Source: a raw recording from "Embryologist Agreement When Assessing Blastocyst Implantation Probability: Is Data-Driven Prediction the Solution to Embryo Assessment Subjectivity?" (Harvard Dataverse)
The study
Embryologists and a model graded videos of human IVF embryos for implantation probability, and the authors asked how far such assessments agree. Grades and outcomes are not given with this movie.

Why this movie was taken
It is one recording of many, not chosen for what it shows, and may be uneventful. It shows one living human embryo in a round microwell of a time-lapse incubator (EmbryoScope-type, inferred). No treatment is recorded, there are no control groups, and insemination method and culture conditions are unknown. Grey is label-free transmitted light at one focal plane, so there are no markers and structures out of focus may be missed. The large ring is the well wall. 466 frames, about 15 min apart (slightly uneven), from 0.7 h to 116.9 h on the instrument's clock; zero is inferred to be insemination. Frame 100 = 25.5 h, 200 = 50.4 h, 300 = 75.4 h, 400 = 100.4 h. Pixel size is not recorded. The source was compressed; frames were shrunk to 360 px, corner labels blanked, and not registered. Abrupt whole-field changes of position, focus or brightness are probably instrument or dish handling.

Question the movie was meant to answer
How does this embryo's appearance change over the recording, and when?

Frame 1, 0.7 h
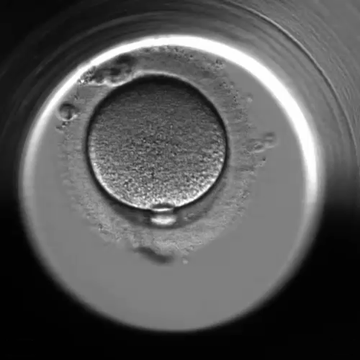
The system is a single human egg at the start of development. It is enclosed by the zona pellucida, the glycoprotein coat seen here as a broad, grainy halo with a few leftover cumulus or corona cells and debris stuck to its outside. A mature egg waits in metaphase of meiosis II. A sperm normally triggers calcium oscillations that release this arrest, so the egg extrudes a second polar body and forms two pronuclei over the following hours. The zygote then cleaves without growing, using maternal stores until its own genome takes over around the four- to eight-cell stage, and may later compact and form a blastocyst. The recording follows how far and how fast this embryo goes along that path.

At 0.7 h the egg is one undivided, round cell with finely granular cytoplasm and no pronuclei visible in this plane. It nearly fills the zona, leaving a narrow perivitelline crescent on one side. There, a small refractile body sits against the egg, most likely the first polar body, which would mean meiosis I is complete. Being nearly stripped of cumulus this early suggests sperm injection rather than conventional insemination, but fertilization itself cannot yet be seen.

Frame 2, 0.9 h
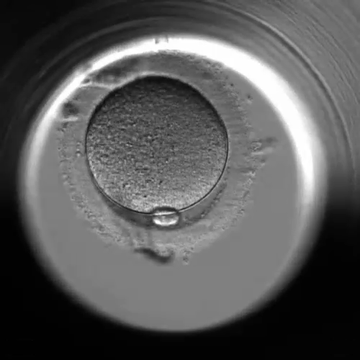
The egg has not visibly advanced in these roughly 15 minutes. It is still one round, undivided cell with evenly granular cytoplasm, and neither a second polar body nor a pronucleus can be seen. That fits the timing: after sperm injection, human eggs usually take about two to four hours to finish meiosis II, so any calcium signalling and spindle activity now would leave no mark in this label-free view.

The sharper cell edge and altered granularity come from a change of focal plane, not a reorganised cytoplasm. The new plane does strengthen one earlier reading: the refractile body is a smooth, membrane-bound oval lying in the perivitelline space against the egg, as expected of an intact first polar body. The egg is therefore probably mature and paused at, or just leaving, metaphase II. Whether a sperm has activated it remains open.

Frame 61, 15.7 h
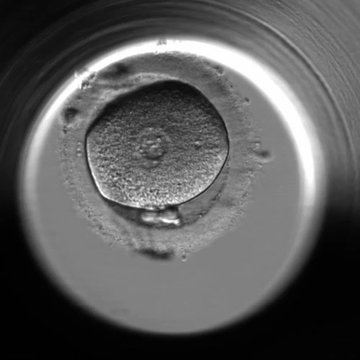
The egg has been activated and is now a pronuclear-stage zygote: maternal and paternal chromosomes have been packed into separate nuclei that have come together near the cell centre. The first polar body loses its smooth oval outline between 1.7 and 2.4 h, so it has probably begun to fragment, and material beside it increases until about 5.9 h. In other human eggs the second polar body appears about 3 h after sperm injection (PMC10794723), so meiosis II probably ends in this window, but the fragments hide the moment. A rounded body lies against the egg by 9.9 h, perhaps the second polar body; the count stays uncertain.

A faint disc appears near the centre at about 6.9 h. Two pronuclei that seem to overlap become visible around 8.9 h and are clear by 10.7 h, though stacking in this plane hides their borders. In other mammalian zygotes, microtubules and dynein draw them together. The small round bodies inside are nucleolar precursors, clustered where the pronuclei overlap. DNA replication is probably under way, but is invisible here.

The zygote has also become angular, flattening along parts of its edge, probably through changing cortical tension. It has not cleaved.

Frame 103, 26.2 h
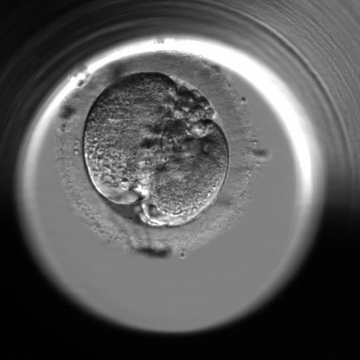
The zygote has completed its first mitosis and is now a two-cell embryo. Up to 20.9 h the pronuclei become clearer, now plainly two side by side, with nucleolar precursors gathered at their shared border. This supports the earlier reading of two pronuclei. In other human zygotes, clustered chromatin at this interface helps the spindle capture both parental genomes.

Both nuclear outlines are still clear at 21.7 h and gone by 22.2 h, so the envelopes have broken down, presumably under CDK1 activity. The angular cell becomes rounder by 22.7 h, probably through mitotic cortical tension, then lengthens and flattens along one side by 24.4 h. A furrow indents one side at 24.7 h, the cleft crosses the cell at 24.9 h, and two rounded blastomeres lie side by side by 25.2 h. Cytokinesis therefore takes about half an hour, presumably driven by an actomyosin ring.

A cluster of small rounded bodies emerges from one end of the cleft as it closes, from 24.9 h, and grows until 26.2 h. These are probably cytoplasmic fragments shed during cytokinesis, though some may be blebs that will be reabsorbed. The polar body material lies near the other end. By 26.2 h narrow clear rims appear at the edges of both blastomeres, where granular cytoplasm has drawn back from the cortex.

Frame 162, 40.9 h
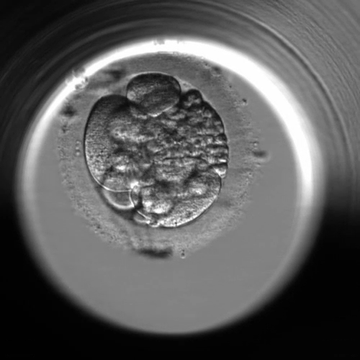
The two-cell embryo rearranges, then goes through a second round of cleavage with increasing fragmentation. Between 26.4 and 27.4 h the blastomeres slide past each other and their interface swings round relative to the polar body material. Broad clear crescents form at their edges from about 27 to 28.4 h, as organelles withdraw from the cortex after division. By 33.7 h the two blastomeres press together along a flat interface.

Division resumes at about 35.2 h. The blastomere farther from the polar body material is cleft by 35.7 h, so at least three unequal blastomeres are visible from then on, including a small oval one; a fourth may lie out of focus or behind fragments. One daughter shows a clear rim at 35.7–35.9 h and a clear cap at its other end at 36.9–38.4 h. These clearings accompany or follow cleavage, suggesting cytoskeletal reorganisation during and after mitosis.

The fragments persist through the two-cell stage, which argues against mostly transient blebs, and by 40.9 h they cover much of one flank. Unstable cortex during cytokinesis probably sheds them, costing the blastomeres cytoplasm. A rounded granular body separates beside the same daughter at 36.7–37.2 h and looks pale and smooth by about 39.4 h. It may be a large fragment pinched off after division, though a small cell going out of focus is possible.

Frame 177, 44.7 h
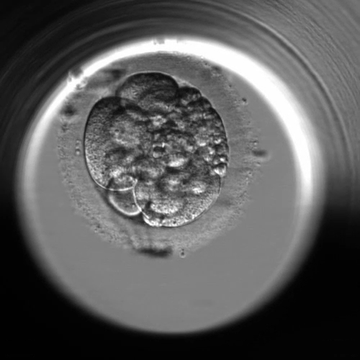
The embryo appears to be in interphase after its second round of cleavage. No blastomere furrows over these 3.8 h, and the visible change is cells settling against one another. The small oval blastomere, rounded at 40.9 h, gradually broadens, and from 43.4 h its edge overlaps the larger neighbour. This probably reflects cortical tension relaxing after mitosis as contacts spread. It is not compaction, since the cell outlines stay distinct.

In that larger neighbour, a pale, round, organelle-poor area with a few darker dots becomes clearer from 43.4 h. It is probably an interphase nucleus with nucleolar precursors. Several pale patches in the opposite blastomere could be more than one nucleus, or just overlying fragments; one plane cannot settle it.

The pale, smooth body persists, wedged between these two blastomeres, which favours an organelle-poor fragment over a short-lived bleb. The other fragments also remain and look coarser and rounder by 44.7 h, though a focus shift could contribute. They still hide whether a fourth blastomere exists.

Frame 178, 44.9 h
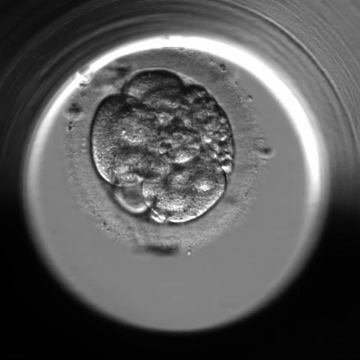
The embryo has not visibly advanced in these 15 minutes and still appears to be in interphase. No blastomere rounds up or furrows, and the contacts between cells are unchanged. The whole well has shifted and the focal plane has moved, so the new contrast inside the cells should not be read as cytoplasmic reorganisation.

The new plane does add some anatomy. A second curved edge is now clearer beneath the small oval blastomere, between it and the fragments. It could be the border of a hidden fourth blastomere, or a large fragment or a neighbour's edge, so the cell count stays at three or more. In the larger neighbour, the pale area keeps its place while a dot within it turns bright, as a refractile nucleolar precursor could when refocused; this mildly supports a nucleus there. The pale patches in the opposite blastomere also persist, but they still cannot be separated from overlying fragments. The smooth, organelle-poor body and the fragmented flank remain, with no sign of resorption.

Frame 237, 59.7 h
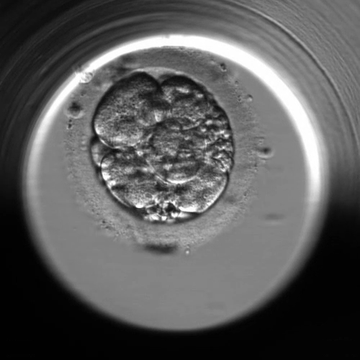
The embryo goes through a third round of cleavage, its blastomeres dividing about two hours apart, then spends the later hours mostly rearranging cells and fragments. At 47.4 h the blastomere opposite the larger neighbour shows a broad clear crescent where granular cytoplasm has withdrawn from its edge, again with division, further support for mitotic cytoskeletal remodelling. A cleft splits that end into two cells by 48.2–48.4 h. The larger neighbour is still whole at 49.7 h, and by 49.9 h a deep cleft cuts across its former position. Probably both divided, although the whole embryo shifts during the second event, so cells changing depth could contribute.

From 48.9 h at least five rounded profiles are visible: the small oval cell, a smooth round cell beside the fragments, the larger neighbour and the two new cells. A round central cell stands out at 50.2 h and again at 59.7 h, fading in between, probably as focus or overlying fragments change; an exact count is not possible.

The smooth pale body flattens into a thin rim from 47.7 h, and small refractile fragments gather nearby by 54.7 h; it may have broken up, or fresh fragments may hide it. Persisting clefts show no compaction. Genome activation would be expected around this stage, but is invisible here.

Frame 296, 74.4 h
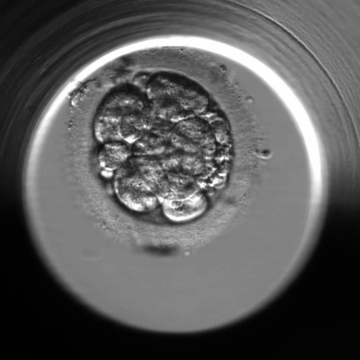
The embryo enters another round of cleavage, but its blastomeres divide out of step. Up to 64.7 h two large, smoothly outlined cells face each other at the end opposite the largest blastomere. One changes abruptly at 64.9–65.2 h, the other at 65.9–66.7 h, and by 67.2 h smaller profiles and fragments replace both, so they have probably divided. The largest blastomere stays whole through 71.9 h, while its neighbours rearrange. It narrows and stretches across the embryo from 72.4 to 73.4 h, its outer end turning pale as granular cytoplasm withdraws. By 73.9 h a cleft sets off a rounded, clear-rimmed cell, implying division some seven to nine hours after its neighbours. Such a lag could reflect a delayed cell-cycle checkpoint or unequal inheritance of cytoplasm, neither testable here.

About seven cell-like profiles are visible at 74.4 h, but the smallest may be large fragments. The central outline from 59.7 h fades by 64.7 h, as cells and fragments shift over it.

The fragment cluster by the lower cells disappears by 67.2 h, through displacement, resorption or focus; those along the flank persist. Notched borders still argue against full compaction.

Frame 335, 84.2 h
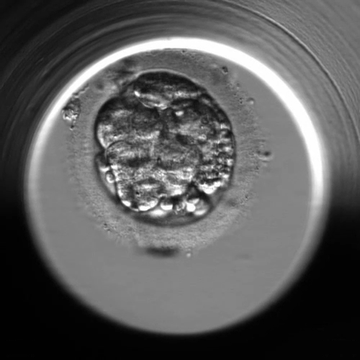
The embryo is starting to compact, though unevenly. Through 78 h, blastomeres rearrange but keep clear outlines and deep clefts. Between 78.4 and 79.2 h two neighbouring central profiles come to share one smooth outline, the first sign of close apposition, though one cell sliding over another could look similar. From about 81.4 h the clefts shallow more widely, and by 84.2 h several central and lower cells form a broad mass whose internal borders are hard to trace. In other mammalian embryos, actomyosin tension at the outer cortex, with E-cadherin holding the contacts, flattens cells together this way. Focus may soften some borders, but the smoother outline of the mass supports real flattening. One flattened cell at the upper end remains set apart by a cleft, so compaction is incomplete.

Fragments stay outside the mass, along the flank and increasingly at the lower end. There the smooth, pale-rimmed cell seen at 74.4 h shrinks from view at 78.2–78.9 h and refractile globules take its place by 79.4 h; it may have fragmented or moved out of plane. Probably the globules lack the contractility or adhesion needed to join.

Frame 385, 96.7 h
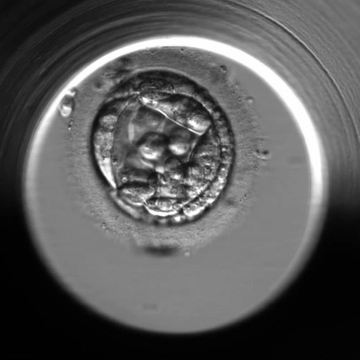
The embryo finishes compacting and then cavitates, becoming an early blastocyst. By 88.4 h most cells have merged into a smooth, rounded mass, with the upper cell and fragments left outside. From 88.9 h sharp polygonal cell borders appear on its surface, and by 90.2 h a pale central area, possibly the first fluid pockets. The mass stays smooth until 91.4 h, then loosens within one interval: by 91.7–91.9 h cells bulge outward and deep clefts return. That suddenness suits a small cavity losing its fluid, though adhesion briefly relaxing during division is also possible.

A small clear pocket is visible again at 92.9 h, a smooth-walled cavity by 93.4–93.7 h, and a large clear one by 94.7 h, growing further by 96.7 h. In other mammalian embryos, outer cells seal with tight junctions and pump sodium inward through Na+/K+-ATPase, and water follows. Cells along the cavity stretch into thin crescents, as expected of trophectoderm under pressure. The expanding embryo presses the fragments, and probably the excluded upper cell, against the zona, which is not clearly thinner yet.

Rounded cells seen across the cavity may lie above or below this plane. The thicker group beside the fragmented flank could be inner cell mass, but this is not yet certain.

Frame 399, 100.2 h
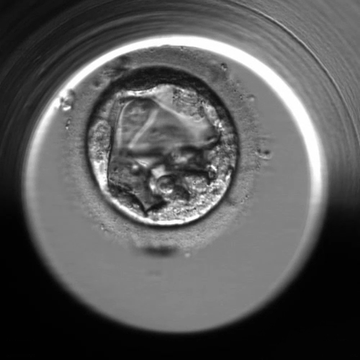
The blastocyst keeps expanding, steadily and without collapse. Its cavity pushes the wall outward until the gap between embryo and zona, distinct at 96.7 h, largely closes by 98.4–98.9 h. After that the zona's inner boundary itself widens, by roughly 6% overall, while its outer edge hardly moves, so the coat is probably starting to thin under pressure. Continued ion pumping with water following, and junctions tight enough to hold the fluid, would explain this.

Pale, straight lines across the cavity spread apart from 97.2 h and are probably borders of trophectoderm cells being stretched flat. Sharp corners where cells meet suggest tension pulling at their junctions. The two bulging cells in the cavity flatten by 99.7 h, so they are more likely wall cells than inner cells.

The beaded row of fragments becomes indistinct, probably squashed against the zona. The thick group I suggested as inner cell mass loosens and thins as the cavity extends into that flank; cells now concentrate at the lower end, but no compact inner cell mass is resolved.

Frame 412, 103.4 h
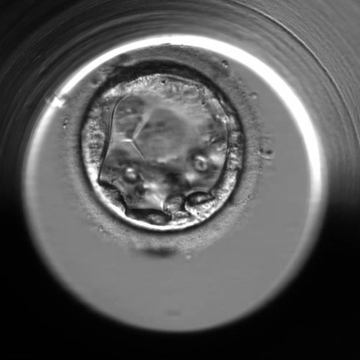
The blastocyst keeps pumping fluid and expanding without collapse. The zona's inner boundary widens by another 8–9% in three hours, over a quarter more enclosed volume if near-spherical. The zona's outer edge barely moves, which strengthens the case for thinning under pressure.

The cavity now pushes into the lower end. The thick, granular cell layer there thins from 101.2 h, and by 102.9–103.4 h mainly shallow crescents and a few bulging cells remain. The opposite flank's wall becomes a smooth arc. Around 101.7 h three trophectoderm borders become visible meeting at a Y-shaped junction, which stays in place as it sharpens. That is how stretched epithelial cells balance junctional tension, though focus may help reveal it.

The lower cell concentration I noted at 100.2 h was not a stable inner cell mass, since it spreads out. Any such group must be small, loose or out of plane; the remaining bulges are candidates only. Refractile globules over the cavity could be vacuoles, or fragments trapped inside or lying over the wall.

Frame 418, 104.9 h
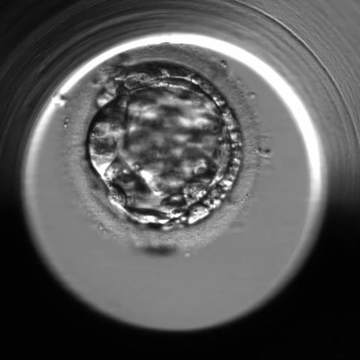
The blastocyst partly collapses, losing cavity fluid within one 15-minute interval. Until 104.7 h it keeps expanding at nearly its earlier pace, stretching the zona's inner boundary by a further 3% or so, while a few lower cells bulge more into the cavity. By 104.9 h the wall has pulled away along the fragment-bearing flank and at the upper and lower shoulders of the opposite side. The trophectoderm on that side thickens into rounded cells, and the cavity looks mottled, probably because the slackened wall crumples over it. The zona's inner boundary springs inward in the same interval, so the coat had been held stretched by pressure. The well and nearby debris hold their place, so refocusing alone is an unlikely cause.

Such speed suggests that junctions briefly leaked and stretched, contractile cells recoiled, rather than that pumping merely stopped. Cell rounding during division can briefly break the seal between cells (PMC11247853); the bulging cells make that possible here, but no division is resolved. Beaded fragments reappear in the reopened gap, confirming that they had been squashed rather than lost. The zona shows no clear breach, and no inner cell mass is resolved.

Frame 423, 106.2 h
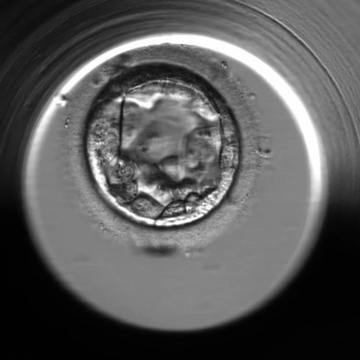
The blastocyst reseals and begins to refill, closing the gaps from its partial collapse over about an hour. Little changes until 105.2 h. The gap at the upper shoulder then narrows from 105.4 h, and the notch at the lower shoulder fills by 105.9–106.2 h, leaving a smooth contour against the zona. Collapse within 15 minutes but gradual recovery fits a brief leak followed by renewed ion pumping, with water following. Junctions must now hold fluid again, but recovery is incomplete: the zona's inner boundary is still about 7% narrower than just before the collapse, so the coat recoiled and has not yet been stretched again.

The cavity loses its mottling by 105.7 h, supporting the idea of a slack, crumpled wall being pulled smooth. Straight, sharp lines appear across it, probably trophectoderm borders back under tension. The beaded fragments blur into a granular band, presumably squashed again, although an inner line beside them leaves it unclear whether that gap has fully closed. On the opposite flank the rounded wall cells stay thick, their cavity face drawn into a sharp straight line.

Rounded, granular cells remain along the lower end and lower cavity. They could be thick trophectoderm or a loose inner cell mass; no division is resolved among them.

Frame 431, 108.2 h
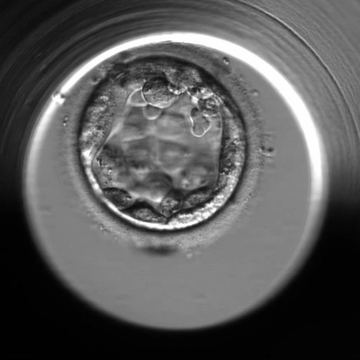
The blastocyst regains about its pre-collapse size: the zona's inner boundary widens by about 7% in two hours, roughly a fifth more enclosed volume if near-spherical, back to where it stood at 104.7 h. Sustained ion pumping through a resealed wall would explain this. On the flank opposite the fragments, the straight inner line swings outward and its lower end reaches the zona by 106.9 h. This line is the cavity face of the thick wall cells seen during the collapse, so the granular band behind its upper part is probably trophectoderm. The fragments on the other flank stay squashed. Trophectoderm borders across the cavity sharpen into a cross-like junction as the sheet stretches, while the lower cells remain shallow domes.

The new activity is at the upper end. A smooth lobe projects into the cavity at 106.9 h, a granular cell is distinct there by 107.2 h, and from 107.9 h several rounded cells or bodies appear, some with clear, organelle-poor lobes. These lobes are probably blebs, where membrane separates from the cortex, and could accompany division, stress or cell death. The cluster is a loose inner cell mass candidate, but displaced fragments or cells brought into focus are alternatives. I see no clear hatching.

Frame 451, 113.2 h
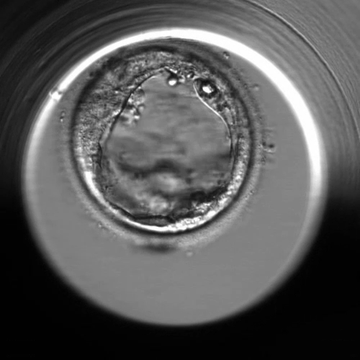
The blastocyst alternates between stretching its zona and losing volume, while its wall cells repeatedly round up and settle. Expansion peaks at about 108.7 h. The zona's inner boundary then narrows by about 7% until 110.2 h, and the wall lifts off the lower end at 109.7 and again at 110.2 h, exposing the beaded fragments. It refills by 111.7 h, then loses about 5% within 15 minutes by 111.9 h, this time with no wide gap. It ends at 113.2 h about 5% wider than at 108.2 h. Nearby debris holds its place throughout, so these are real contractions. Small leaks that reseal would explain the saw-tooth; contractile recoil of the wall could add to it. The coat is still thinning without a visible breach.

The upper cells I proposed as a loose inner cell mass flatten by 109.2 h, so that reading no longer holds. New smooth spheres bulge into the cavity from 110.9 h, then give way to small refractile bodies by 112.4 h. Mitotic blebbing could explain the transient lobes, but the residue also suggests some cells are dying or being shed; no division is resolved.

The lower domes flatten, yet a broad granular band remains between cavity and zona. It is widest on the flank opposite the main fragment row, where its inner border is pulled straight at 112.4 h, so it is probably thick trophectoderm seen obliquely, with squeezed fragments elsewhere. No compact inner cell mass is identifiable.

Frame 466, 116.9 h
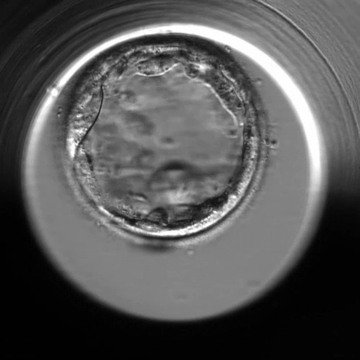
The blastocyst goes through its deepest late contraction, then refills and ends the recording at its largest size so far. Expansion peaks at 113.7 h, while wall cells on the flank opposite the fragments thicken and lean into the cavity from 113.4 h. The zona's inner boundary is already about 6% narrower at 114.2 h, though the cavity still looks clear. By 114.4 h the wall has drawn inward, the cavity is mottled, and a row of refractile beads fills the gap along one flank and the lower end. These are probably the squashed fragments again, so fragments make up much of the granular band there. The stretched coat recoils elastically as pressure falls, about 10% in all by 114.9 h.

By 114.9 h the gap has largely closed, about half an hour after it opened, but size returns more slowly: the inner boundary passes its 113.7 h peak only in the last half hour, ending about 5% beyond its 113.2 h size. Resealed junctions and continued ion pumping would explain this.

Rounded cells bulge into the upper cavity from 115.2 h, then broaden into low domes, probably trophectoderm settling. No compact inner cell mass is resolved, and I see no hatching. This expanded blastocyst's appearance alone cannot establish implantation potential.

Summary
One human egg becomes an expanded blastocyst over 116.9 h, with no visible hatching. The egg is activated and shows a faint pronuclear disc at about 6.9 h and two clear pronuclei by 10.7 h. Their envelopes disappear between 21.7 and 22.2 h as the zygote enters mitosis; it furrows at 24.7 h and is two cells by 25.2 h. Further cleavages begin around 35–36, 47–50 and 65–74 h, partitioning the egg's cytoplasm; the blastomeres become unequal, divide out of step and shed fragments, which hide exact counts. From about 78–81 h the cells flatten together, forming a compact mass by 88.4 h, presumably through cortical actomyosin and cadherin adhesion, while fragments stay outside. The mass loosens abruptly at 91.7 h, and a large cavity opens between 93 and 94.7 h. Trophectoderm presumably pumps ions inward, with water following through a sealed epithelium, so pressure stretches the wall and apparently thins the zona. From 104.9 h expansion becomes a saw-tooth: the blastocyst collapses at 104.9 h, shrinks more mildly over 108.9–110.2 h and at 111.9 h, and collapses again at 114.2–114.4 h. Each time it refills and grows beyond its previous peak.

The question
The movie answers the question clearly for the main stages and partly for the details. The embryo is one cell at 0.7 h, two cells at 25.2 h, a cleaved and fragmented embryo at 40.9 h, partly compacted at 84.2 h, cavitated by 94.7 h, contracted on four occasions after 104.7 h, and largest at 116.9 h. The onset of cavitation is less certain, since pale areas at 90.2 h may be earlier fluid pockets lost at 91.7 h. A single plane and many fragments leave cell counts after the first cleavage, the details of later divisions, and the presence of an inner cell mass unresolved. Appearance alone does not reveal chromosome content or implantation potential, and one embryo without comparison supports no prediction.

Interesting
First, the blastocyst collapses within about 15 minutes at 104.9 h, closes the gap in about an hour, but needs three to four hours to stretch the zona as far as before. Three further contractions follow. This suggests brief junctional leaks followed by renewed pumping; other human blastocysts also collapse fast and mostly re-expand within 3 h (PMC11247853). I am confident of the asymmetry, less of its cause. In mouse blastocysts, labelled junctions and chromosomes, a cavity tracer and Na+/K+-ATPase inhibition could separate leakage, mitosis and pumping.

Second, the fragments persist from first cleavage, stay outside the compacting mass, and reappear as beads when the wall pulls back. The embryo may exclude bodies that lack adhesion or contractility. Exclusion seems likely, but its mechanism is a guess; membrane, DNA, E-cadherin and myosin labels in donated embryos would test it and show whether some "fragments" are cells.

Third, no stable compact inner cell mass appears, since candidate groups spread or vanish. It could be small, loose or simply out of plane, so confidence that it is absent is low. Focal stacks, then NANOG, SOX17 and GATA3 staining, would count each lineage.

